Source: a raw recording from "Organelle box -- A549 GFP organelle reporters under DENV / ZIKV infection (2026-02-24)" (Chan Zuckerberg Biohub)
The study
Live A549 human lung adenocarcinoma cells, each well carrying one GFP-tagged organelle marker, were imaged in 3D every 6 h on a spinning-disk confocal, either uninfected (two replicate wells) or infected with Dengue or Zika virus.

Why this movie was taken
It is one of nine fields with this marker from the Dengue well, C2, in a collection made to compare organelles across conditions; it was not chosen for what it shows. Two grey panels show the same field. Left: GFP-tagged TOMM70, marking the mitochondrial outer membrane, as a maximum projection that may not span the cells' whole depth; gamma 0.7, fixed contrast, brightest parts can saturate. Right: label-free phase, one plane, reconstructed from brightfield. Four frames, at 0, 6, 12 and 18 h after the first; filming began a few hours after virus was added, exact delay and dose not given. 0.352 µm per pixel, so each panel is about 210 µm wide. No channel reports which cells are infected. Cells can move, divide or detach unseen between frames. Bleaching, drift and focus are uncorrected. Fields of one well may overlap and are not independent replicates.

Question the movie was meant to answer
In a well given Dengue virus, do the amount, shape or distribution of the mitochondrial marker, or the number and appearance of the cells, change over 18 h, and how does this compare with uninfected and Zika wells?

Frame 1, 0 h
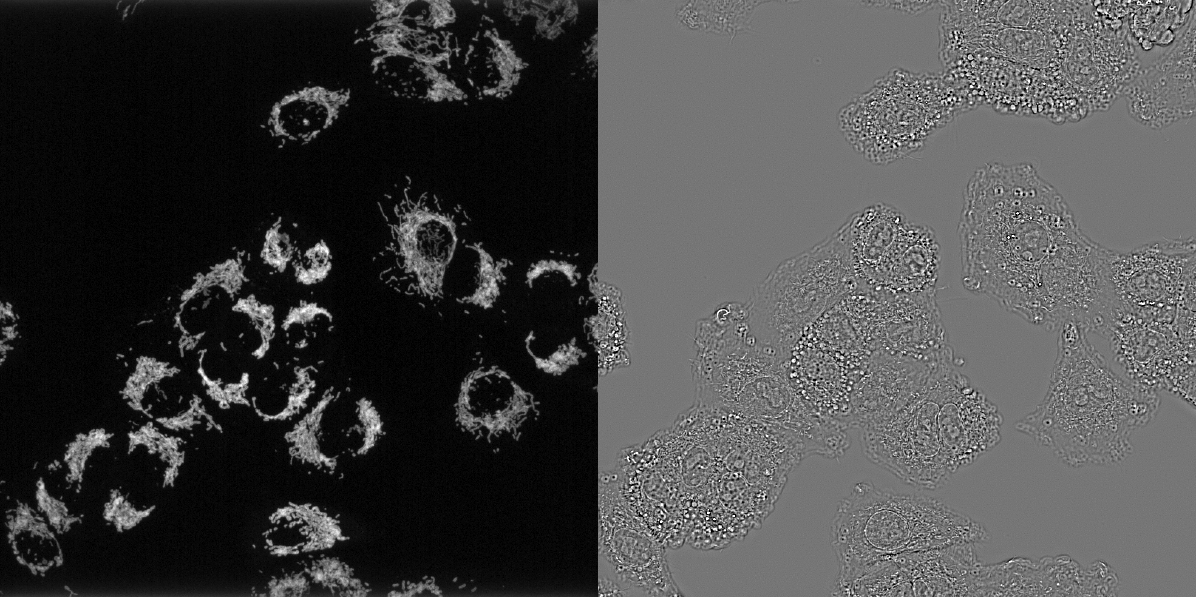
A549 cells, an alveolar-type lung epithelial line, spread and grow here as small islands. GFP-TOMM70 marks the mitochondrial outer membrane, where TOMM70 is a receptor for imported proteins and, in other work, a partner of the antiviral adaptor MAVS. Mitochondria normally balance fusion against fission while microtubule motors position them. Dengue enters by endocytosis and replicates on remodelled ER, which contacts mitochondria. Other studies report both elongation, through reduced DRP1 activity, and fragmentation, through mitofusin cleavage, so this series asks which, if either, appears over 18 h.

At this first time point the cells still keep organised mitochondrial networks. Most gather short, interwoven tubules into a ring or one-sided crescent beside the nucleus, leaving the thin cell margins nearly empty; the crescents probably reflect clustering near the microtubule-organising centre, though the projection may miss mitochondria at other depths. One well-spread cell instead sends longer tubules outward, so network shape already varies between neighbours. Two small, adjacent compact cells may be recent daughters. In phase, most cells are flat and attached, and some are packed with refractile granules, possibly lipid droplets or vesicles. Widespread cell death is not evident. Because virus was added hours earlier and infection is unmarked, this is not an uninfected baseline.

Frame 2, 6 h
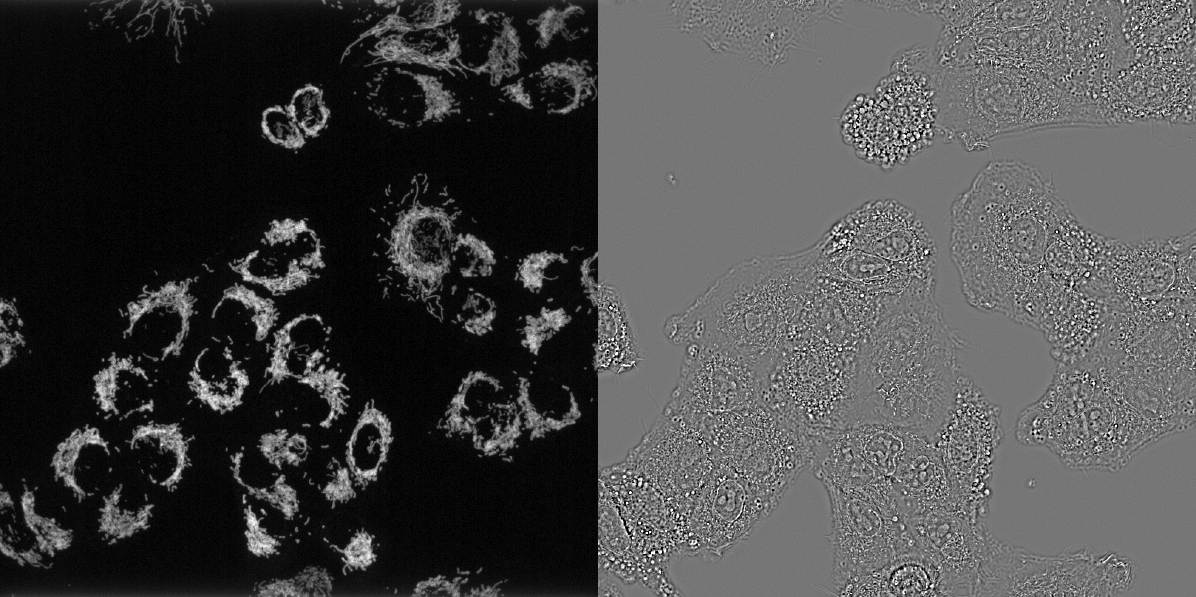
The cells keep growing and dividing, and their mitochondria show no shared shift toward fragmentation or elongation. One cell beside the upper island, with a single mitochondrial ring at 0 h, has been replaced by two small touching rings in a compact, granular body. This is probably a division whose daughters inherited mitochondria and have not yet respread, although mitosis was not captured and the rounded, granular state could also reflect stress. The well-spread cell's neighbour has changed in the same way: its one crescent has given way to two small networks in two granular bodies, together carrying about the same TOMM70 signal as before, as expected if one mitochondrial pool was shared out. At the bottom of the central island, a gap has closed where three networks have become about six, so divisions as well as movement probably filled it.

The compact pair suspected earlier of being daughters now looks flatter, with mitochondria around two nuclei, which supports that reading. The large granular cell at the upper island's lower edge has given way to a thin, smooth one, so granularity may be passing.

Most cells still hold interwoven tubules in perinuclear crescents, and the well-spread cell keeps its outward-reaching tubules. TOMM70 signal in the field rises by roughly a fifth, in step with the area cells cover. Any Dengue effect is subtle, confined to unidentified cells, or not yet developed.

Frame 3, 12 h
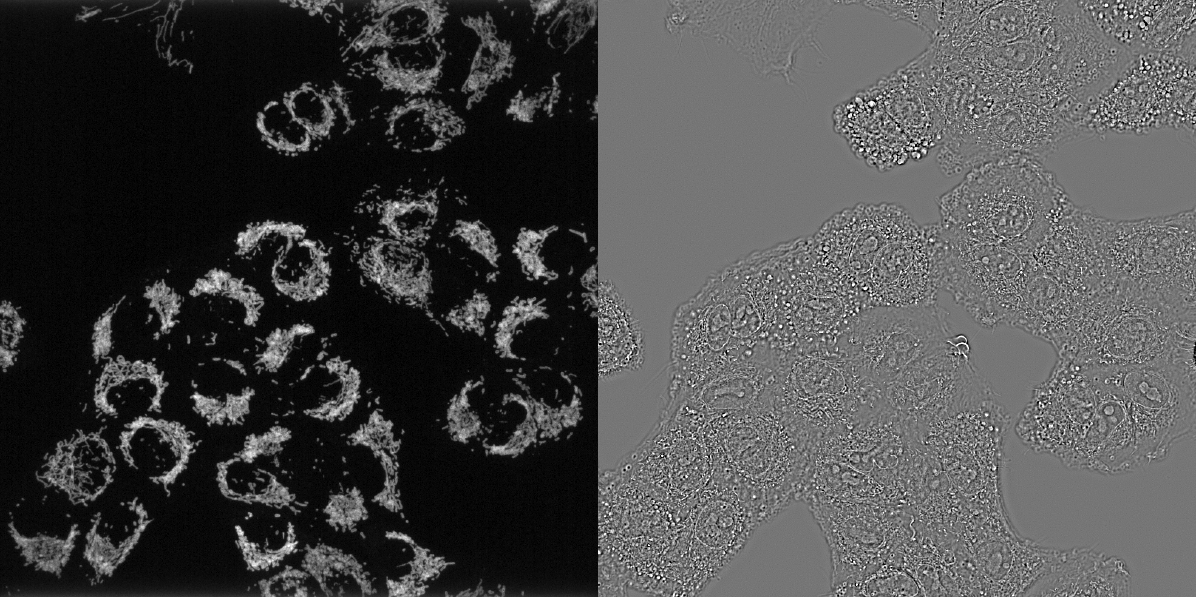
The cells keep dividing and spreading, and the three islands now touch, which argues against widespread Dengue-induced arrest or killing so far. The compact granular pair has opened into two larger mitochondrial rings and joined the upper island; that supports recent division over terminal stress, although the cells remain granular. The other granular pair, beside the well-spread cell, has flattened and lost most of its granules, so there the compact state was temporary.

The well-spread cell's place is now occupied by two networks around two nuclei, and its long outward tubules have been replaced by a tighter mesh with short peripheral pieces. Division probably explains this: both members of the neighbouring pair are still present, making four networks where there were three. In other work, DRP1 fragments mitochondria for mitosis and interphase networks are fused again afterward [PMC8595210]. Local virus-induced fission remains possible for the shortening, but would not by itself supply the extra nucleus. At the central island's left edge, two closely paired nuclei flanked by small mitochondrial clusters also suggest new daughters.

Elsewhere, crescents have changed orientation as cells rearranged, but their tubules remain interwoven. Total TOMM70 signal keeps rising with cell coverage while the mitochondria themselves are no brighter. A population-wide infection effect is still not evident.

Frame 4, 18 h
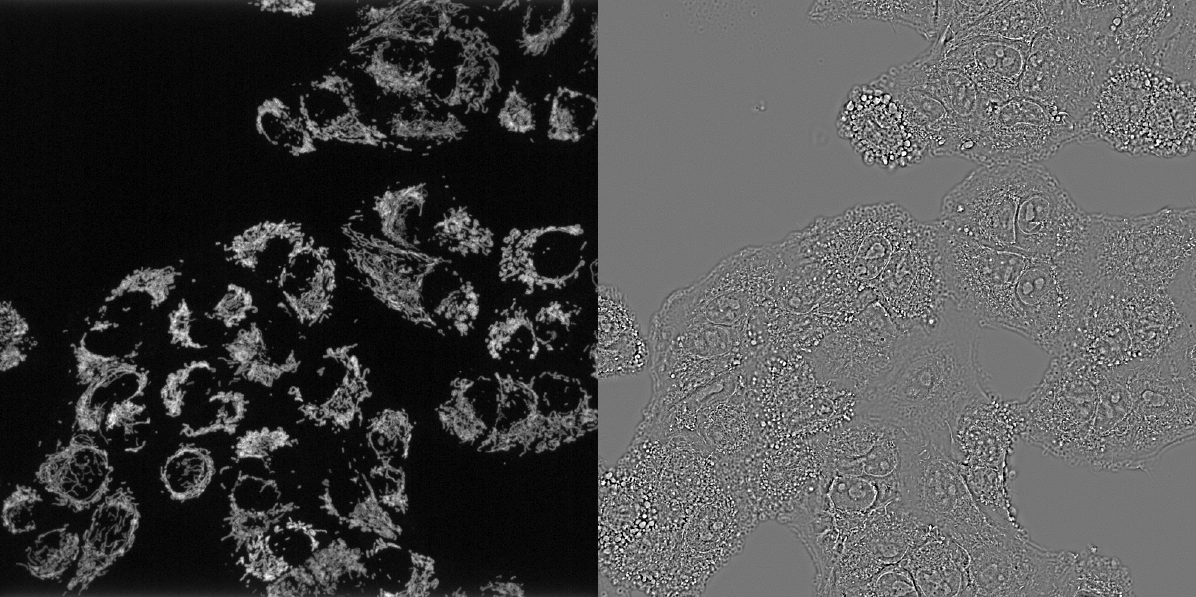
The cells keep dividing and rearranging while their mitochondria become more varied, but without one shared shift. In the former well-spread cell's territory, one of the two tight meshes has opened into long, nearly parallel tubules, so the shortening was temporary. That fits refusion and respreading after division better than sustained virus-induced fission, although Dengue-linked elongation or simple stretching could look similar. The two pairs of nuclei lying here need no further division: they match the four cells already present at 12 h, now packed closer. The neighbour's two descendants hold short, beaded clumps right beside the long tubules, so network form differs sharply between adjacent cells.

The compact pair has diverged: one cell flattens into the upper island while its partner stays rounded and strongly granular, so recent division explains only part of its state; stress or infection is possible. Granular cells are also prominent at the lower left and in the middle of the central island. At that island's right edge, a single crescent has been replaced by two stacked networks in a narrow, granular body, probably another pair of new daughters, though retraction is not excluded. Elsewhere thin tubules cage some nuclei.

The sparse cell at the upper left has left or detached. Mass death and general TOMM70 loss remain absent; attributing local differences to Dengue needs an infection marker and matched controls.

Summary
A549 cells position their mitochondria on the cytoskeleton and reshape them by fusion and fission, so network form follows spreading, division and crowding. TOMM70 reports this outer-membrane architecture, but not respiration or viral replication. At 0 h, most cells held interwoven tubules in perinuclear rings or crescents, while one well-spread cell sent tubules outward. By 6 h, a single ring had been replaced by two in a compact, granular body, the well-spread cell's neighbour had become two small networks, and about six networks filled the lower central island where there had been three; all are probably divisions between frames. By 12 h, the islands touched, and the well-spread cell's place held two tighter networks, probably after its own division. By 18 h, one of these showed long, nearly parallel tubules, consistent with refusion and respreading, while the neighbour's two descendants held short, beaded clumps. One of the compact pair had flattened into the upper island; the other stayed rounded and granular. Cells became more numerous and crowded overall, without widespread death.

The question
Partly. Cell cover rises from about 55% to 70% of the field over 18 h, and total TOMM70 signal about 1.5-fold, mainly because there is more cell area; mitochondria are on average about 10% dimmer, which bleaching or spreading could explain. Mitochondrial shape and position change locally, most clearly between 12 and 18 h, but elongated and clumped networks coexist, and a field-wide measure of tubule length stays flat. Granular cells at 18 h could be stressed, infected or neither. This movie has no infection marker and no pre-infection frame. In one companion field from each of the two uninfected wells, cover also grew and total signal rose 1.3- to 1.4-fold with flat tubule length, and granular compact cells were present there too, so granularity alone is no sign of Dengue. In one Zika field, already crowded at the start, signal rose about 1.15-fold. One field per well cannot settle the comparison, and absence of a shared change does not exclude effects in a few infected cells.

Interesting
1. At 18 h, the long tubules in the former well-spread cell's territory run roughly along a boundary with neighbouring cells. Contact or tension may align microtubules and mitochondria there. Alignment is fairly clear, the cause uncertain; image tubulin and mitochondria every few minutes, then perturb microtubules or contractility.

2. The compact pair takes different paths: one cell spreads by 18 h while the other remains granular, whereas both members of the pair beside the well-spread cell flattened by 12 h. If the compact pair are sisters, they may differ in adhesion, stress or infection. Sisterhood is probable, the cause unknown; track them continuously, then stain for dengue NS3 or dsRNA, lipid droplets and cleaved caspase-3.

3. Some neighbours form mirror-image crescents, at the right at 0 h and lower left at 0 and 6 h. Paired daughters might inherit opposed centrosome positions, but chance packing is possible. Confidence is low; label centrosomes, follow lineages and compare sister pairs with unrelated neighbours in all wells.

